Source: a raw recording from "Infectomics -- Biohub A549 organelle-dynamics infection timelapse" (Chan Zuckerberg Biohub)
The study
A collection of live A549 human lung adenocarcinoma cells carrying fluorescent reporters, filmed over time on Mantis, a correlative label-free and light-sheet microscope, to follow organelles during infection. With this marker there are 45 fields given dengue virus (MOI 5, five wells) and 9 uninfected fields (one well).

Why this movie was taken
It is one dengue field among many, not chosen for what it shows; it may be uneventful. Left panel: green is SEC61B (endoplasmic reticulum), magenta is pAL40, a viral infection reporter. From general knowledge, not the record, such flavivirus sensors are anchored in the endoplasmic reticulum and are designed to move into the nucleus once cut by the viral protease. Right panel: label-free phase of the same field, one plane. 67 frames, 30 min apart, 3 to 36 h after infection (the archive's 'hours post perturbation' taken as the first frame); 0.227 µm per pixel. Fluorescence is a projection that may not span the whole cell depth, shown at gamma 0.7 and fixed contrast; the brightest parts can saturate. No correction for bleaching, drift or focus was added. Fields of one well can overlap.

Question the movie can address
Do the distribution and brightness of the reporter and ER marker, and the cells' shape and number, change over this period, and if so when and in which cells?

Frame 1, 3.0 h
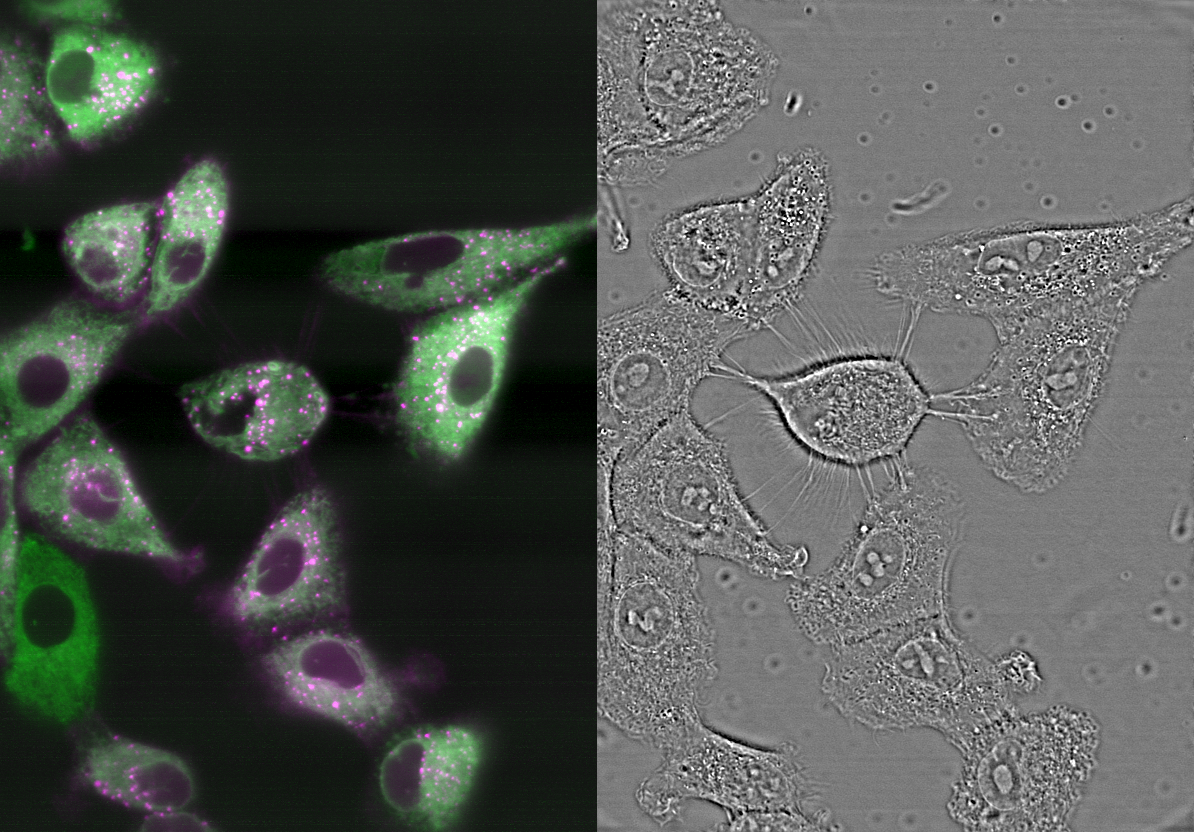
These A549 lung epithelial cells carry SEC61B, a subunit of the translocon through which new proteins enter the endoplasmic reticulum (ER), so it outlines the ER and the nuclear envelope continuous with it. Dengue translates its polyprotein at this membrane and, as known from other work, remodels it into replication sites. The pAL40 reporter should stay in the cytoplasm until viral NS2B-NS3 protease cuts it and the freed part enters the nucleus, so the experiment asks which cells make active protease, and when.

At 3 h the cells look largely healthy: most are spread, with intact nuclei and prominent nucleoli in phase, and SEC61B fills the cytoplasm without obvious clumping. pAL40 sits mainly in cytoplasmic puncta, possibly endosomes, lysosomes or reporter aggregates, and weakly along cell edges and fibres. Several nuclei already hold a faint pAL40 haze; this early it is more likely baseline leak or out-of-focus signal than cleavage, so infection must be judged by a rise above it. Expression varies, and one SEC61B-bright cell shows almost no pAL40, so it could be infected without reporting it. The central cell has rounded up, leaving retraction fibres anchored around it, with an irregular ER-free area inside; it is probably in or near mitosis, though early detachment is possible.

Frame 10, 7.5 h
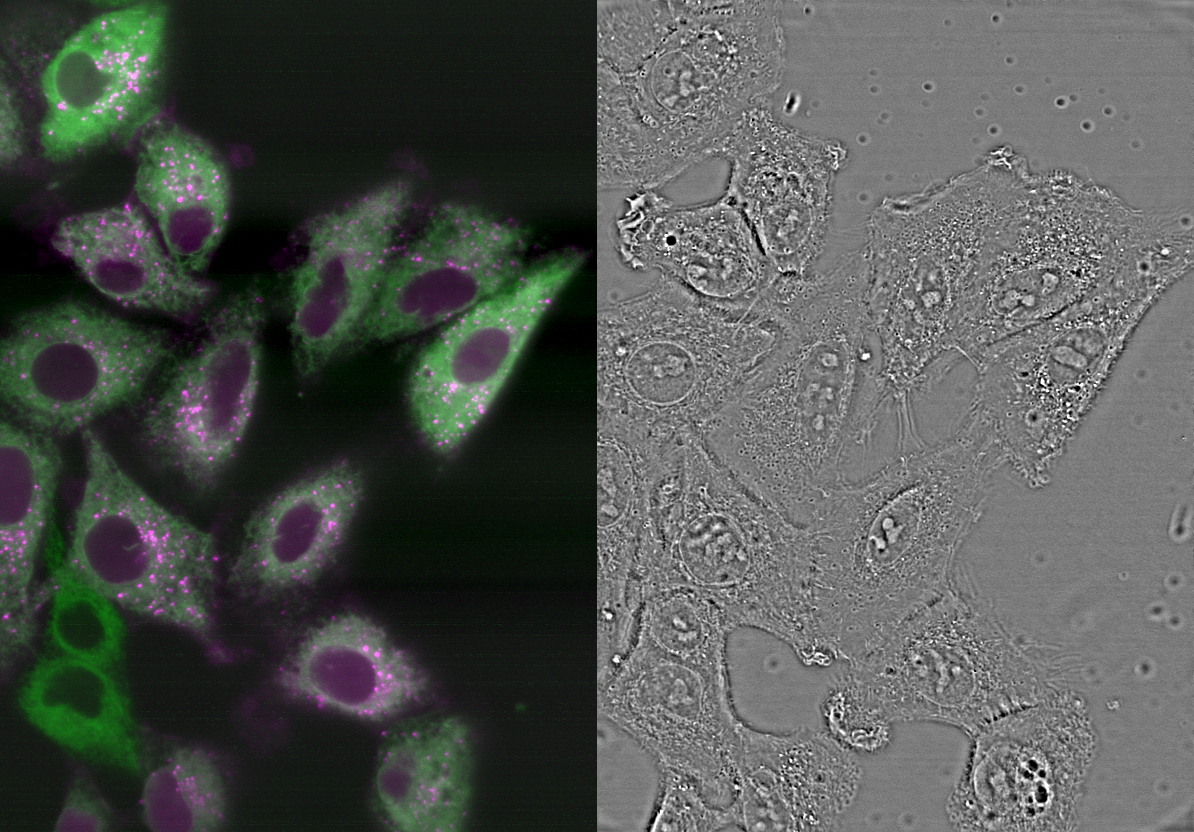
The culture is still proliferating, with no sign yet that infection is blocking the cell cycle. The rounded central cell was indeed in mitosis: by 3.5 h it has split in two, and by 4 h both daughters have re-formed, SEC61B-outlined nuclei. They spread side by side and then crawl apart after about 5 h, one joining the neighbours beside the open area. The SEC61B-bright, pAL40-poor cell follows, rounding at 4 h and appearing as two cells by 4.5 h. Both daughters also lack reporter, so the deficit is inherited and this lineage remains uninformative about protease.

pAL40 stays mostly in cytoplasmic puncta, and most nuclei keep an unchanged haze like that of uninfected cells of the same age. The exception is the SEC61B-bright reporter cell at the open area, whose nuclear signal is flat to about 5 h but roughly half again as strong by 7.5 h. That could be the first protease activity, though one cell is too few to call it. From about 5.5 h one cell at the lower edge gains phase-visible vacuoles beside its nucleus, large by 7 h, possibly macropinosomes or swollen endosomes; a single cell cannot tie this to dengue.

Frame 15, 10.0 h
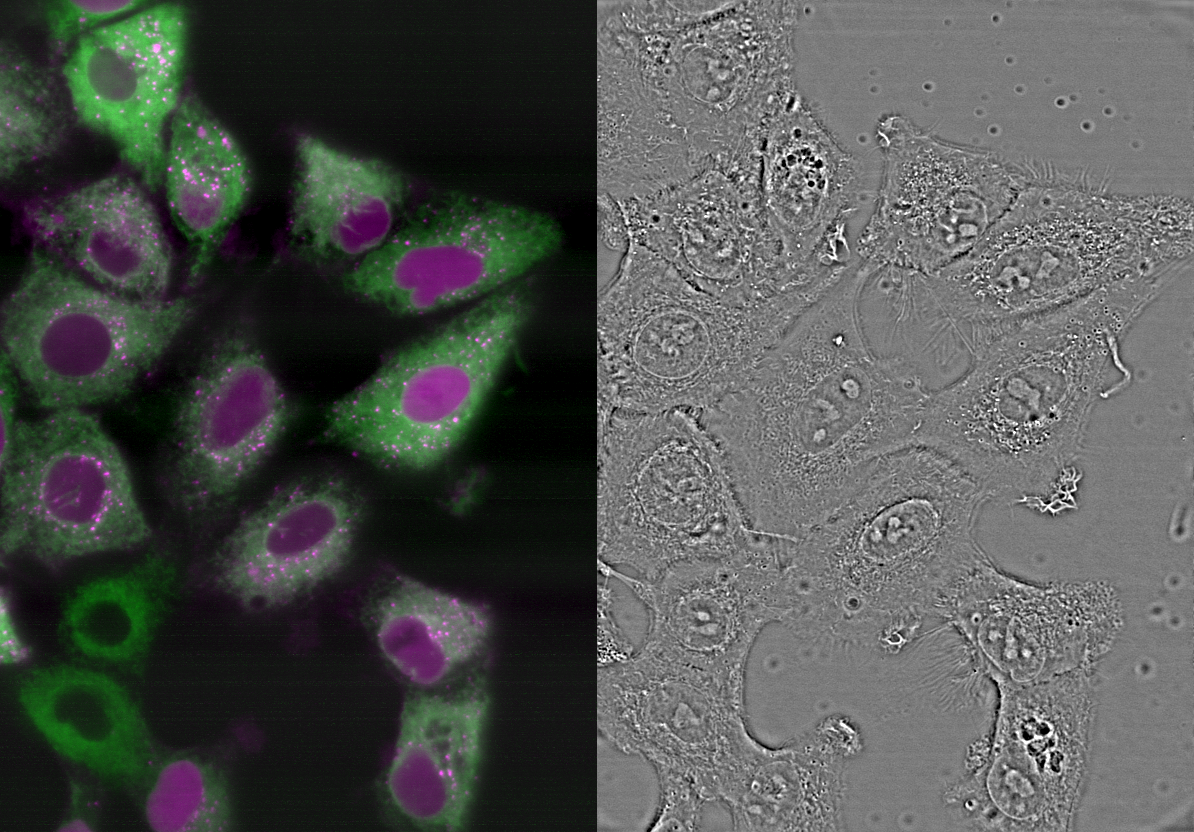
Viral protease has probably become active in some cells. Nuclear pAL40 climbs from about 8 h in two neighbours at the open area, the SEC61B-bright one and the one with a lobed nucleus, roughly doubling or more by 10 h; several others, including the lower cells, rise more modestly. The rise is uneven: the brightest SEC61B cell, in the upper group, keeps a pale nucleus, and the reporter-poor daughters stay dark. That argues against a field-wide brightness change, and the steepest risers were already spread, so flattening explains little. Uninfected cells of the same age keep dark nuclei, so cleaved reporter accumulating in nuclei fits best. In another cell line, a similar ER-anchored reporter also began to translocate about 8 h after dengue infection (PMC9640912). Cytoplasmic puncta become fewer, but they do so at a similar pace in uninfected fields, so their loss is not evidence of cleavage.

SEC61B still fills the cytoplasm without obvious collapse. A second cell, in the upper group, ruffles at 8–8.5 h and then fills with vacuoles from 9 h, which supports macropinosomes; its link to infection remains open.

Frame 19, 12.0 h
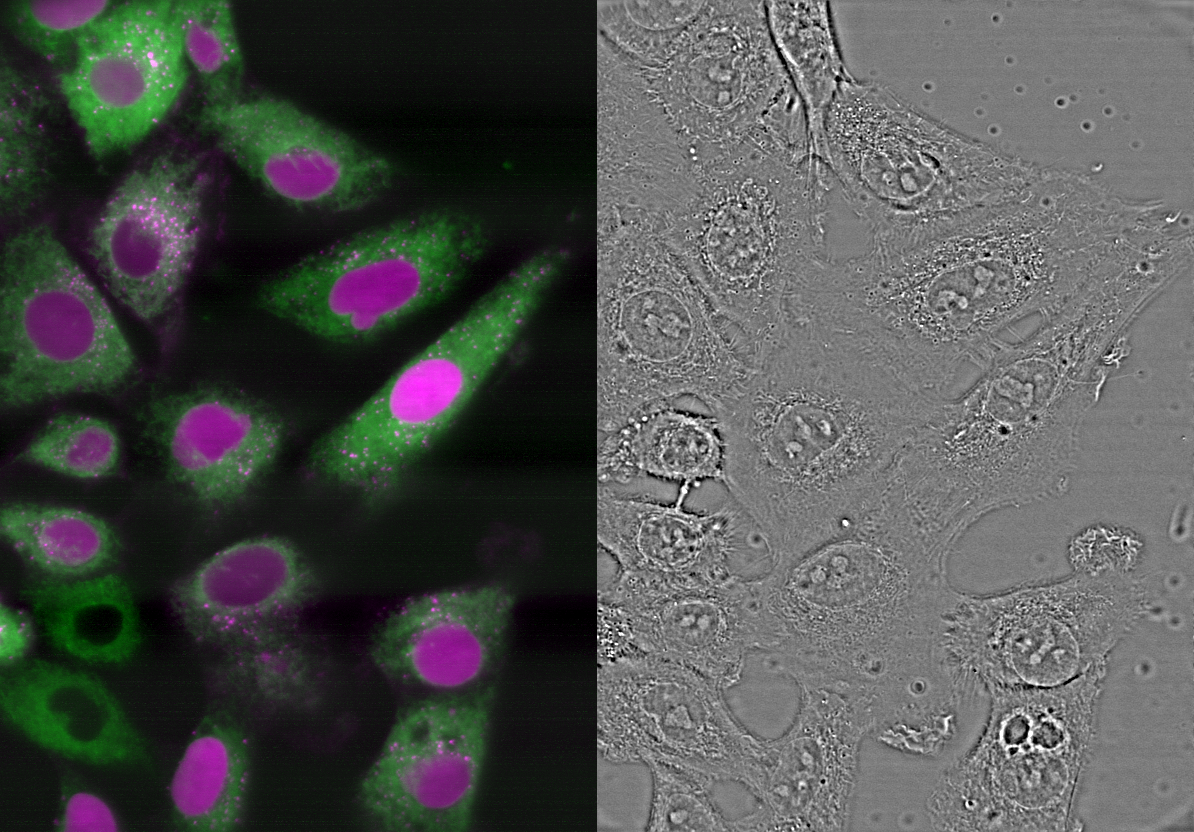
Reporter cleavage is probably spreading through the field. The SEC61B-bright cell at the open area leads, with nuclear pAL40 climbing at each step toward the display limit. The lobed-nucleus neighbour, the central cell and the lower cells rise more modestly. The punctate cell in the upper-left group lags, and the reporter-poor daughters stay dark, so timing differs between cells, perhaps through uneven viral entry, translation or reporter dose.

A left-hand cell that already held nuclear pAL40 rounds up by 10.5 h, and its nuclear signal disperses as expected when the envelope opens. Two daughters are present at 11 h, and both nuclei regain reporter by 12 h. The nuclear pool is therefore probably soluble and re-imported, and if this cell is infected, infection has not blocked its division.

The upper vacuolated cell elongates and crawls toward the edge of the field. It still holds several vacuoles at 11.5 h, and the part left in view at 12 h has none, so their fate cannot be followed with certainty; able to migrate, the cell does not look badly damaged. In the lower cell, vacuoles instead consolidate into two large ones, probably by fusion. SEC61B shows no clear collapse.

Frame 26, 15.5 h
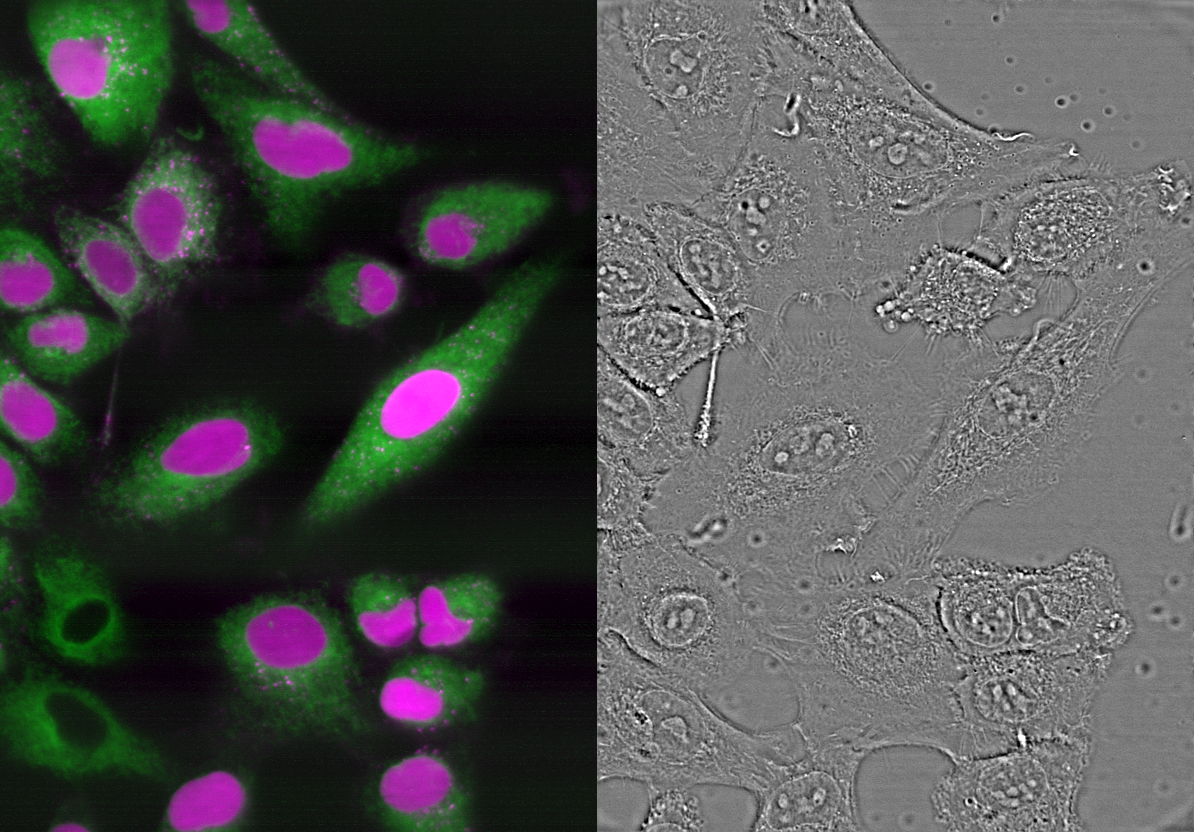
Most reporter-expressing cells now hold strong nuclear pAL40, yet they keep dividing, so any infection has not stopped the cell cycle. Five parents divide here: the punctate upper-left cell, both lower cells at the open area, the large left-hand cell and, by 15.5 h, the lobed-nucleus cell, one of the earliest steep risers. In mitosis pAL40 spreads through the cell but is excluded from the chromosomes, then refills daughter nuclei within about 30–60 min, supporting a soluble, re-imported pool.

Compact daughters can look brighter simply because they are thicker. The rise in the undivided SEC61B-bright upper-left cell and the lower-central cell, both pale at 12 h, is therefore better evidence for continuing cleavage. The diffuse cytoplasmic pool supports it: by 15 h it has fallen to little more than a third of its 3 h level, against about two-thirds or more in uninfected fields, whose nuclei stay dark. That looks like precursor being used up, which simple leak would not explain. The accompanying loss of puncta is less telling, because uninfected cells lose them too.

The lower cell clears its vacuoles by 14 h, before its metaphase plate at 14.5 h, so they were reversible. SEC61B remains spread through the cytoplasm, without collapse.

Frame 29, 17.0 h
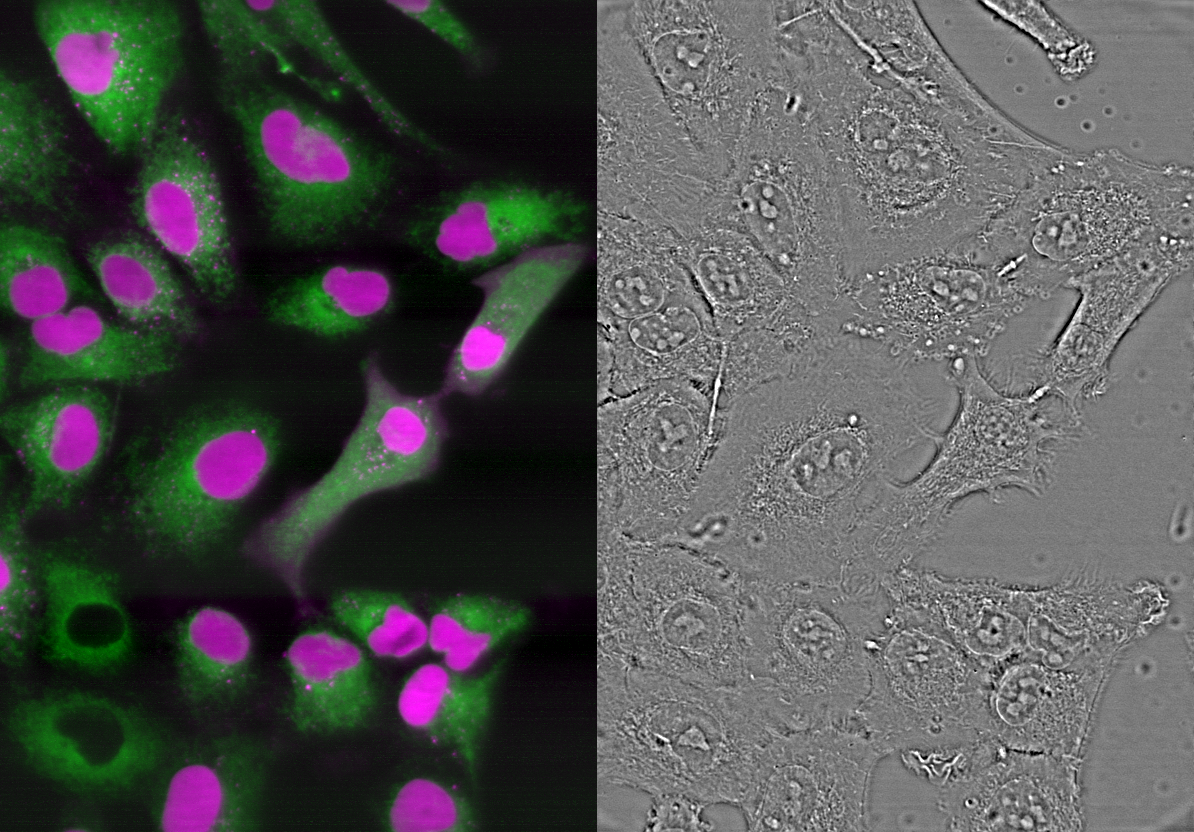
Even the cell with the strongest nuclear pAL40, the SEC61B-bright leader at the open area, now divides, so neither high reporter cleavage nor any infection behind it has blocked mitosis. It contracts to a spindle shape on long attached tails with a mid-cell chromosome plate at 16.5 h, when pAL40 floods its cytoplasm. By 17 h two daughters have bright, compact nuclei but still hold a diffuse cytoplasmic pool, so re-import looks under way but incomplete.

The lower-central cell follows the same cycle slightly earlier: in metaphase at 16 h, ER is cleared from the spindle region and pAL40 reaches thin margins beyond the SEC61B network, supporting a soluble rather than ER-bound pool. Its two daughters already hold nuclear reporter at 16.5 h.

In the punctate upper-left pair, nuclei brighten as the cells respread, which suggests continued import, probably with new cleavage. The reporter-poor daughters stay dark, and SEC61B in interphase cells shows no collapse.

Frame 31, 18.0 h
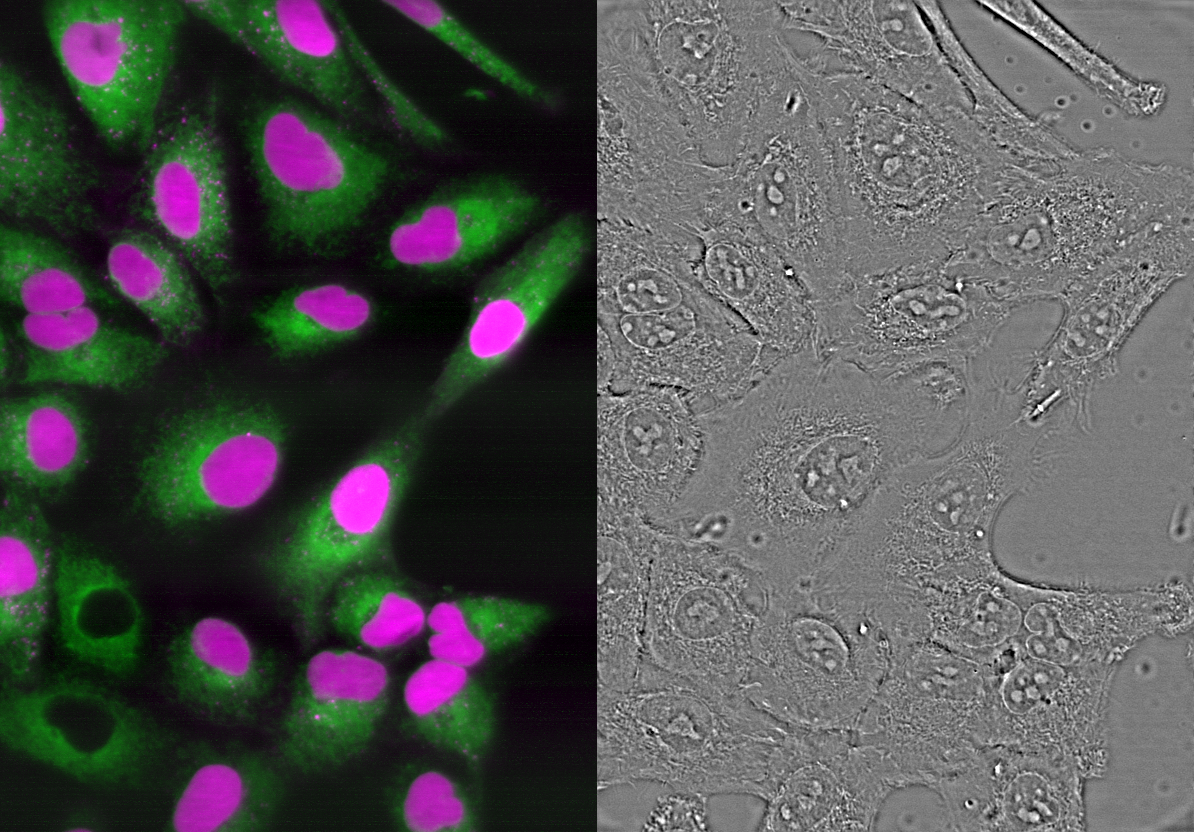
The leader's two daughters complete mitotic exit by rebuilding an import-competent nucleus. The diffuse cytoplasmic pAL40 left at 17 h drains mostly by 17.5 h and is nearly gone at 18 h, while both nuclei enlarge and become the brightest in the field, possibly saturating. Much of this rise is therefore re-import of the parent's pool into nuclei that are still compact, not necessarily new cleavage.

Both daughters flatten and respread, nucleoli become visible again in the lower one, and its SEC61B network regains a denser zone beside the nucleus, so ER organisation recovers within about an hour. A thin process still extends between the sisters, perhaps an intercellular bridge or a trailing tail. Puncta persist near the lower daughter's nucleus as the diffuse pool clears, supporting a separate, non-importable pool.

Elsewhere, nuclear pAL40 changes little, suggesting slower net accumulation, though bright nuclei could hide further gain. The reporter-poor daughters stay dark, and no cell visibly dies.

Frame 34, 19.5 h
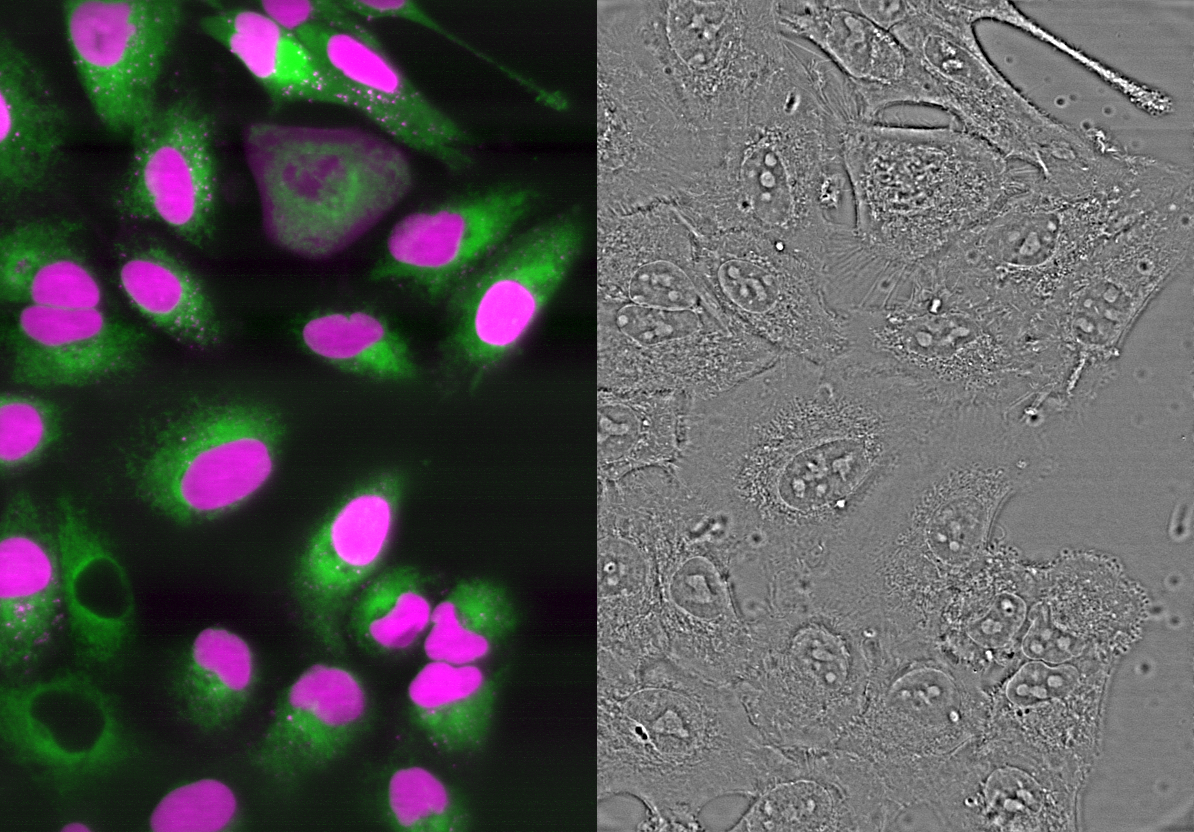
Another cell with strong nuclear pAL40, the large one in the upper group, is probably entering mitosis, so reporter accumulation still does not prevent division. At 19 h it has an intact nucleus with clear nucleoli. By 19.5 h the nuclear outline and nucleoli are gone in phase, and dimmer pAL40 fills the cell out to margins beyond the SEC61B network. An irregular ER-poor centre fits prometaphase, when the envelope opens and nuclear contents dilute into the whole cell. Nuclear rupture is an alternative, but the reporter stays inside the cell, arguing against plasma membrane failure. Dimming here is therefore redistribution, not loss of protease activity.

Most other nuclei still gain pAL40, by roughly a tenth since 18 h, so accumulation has slowed but not stopped. Two cells with intense nuclear pAL40 crawl in from the upper edge, one SEC61B-bright with a dense ER zone beside its nucleus, so migration as well as division adds cells here.

The leader's daughters part: the process between them has retracted by 19 h, and the upper one respreads. In the cluster at the open area, one cell's margin becomes broad and beaded by 19.5 h, probably ruffling or blebbing. The reporter-poor daughters stay dark.

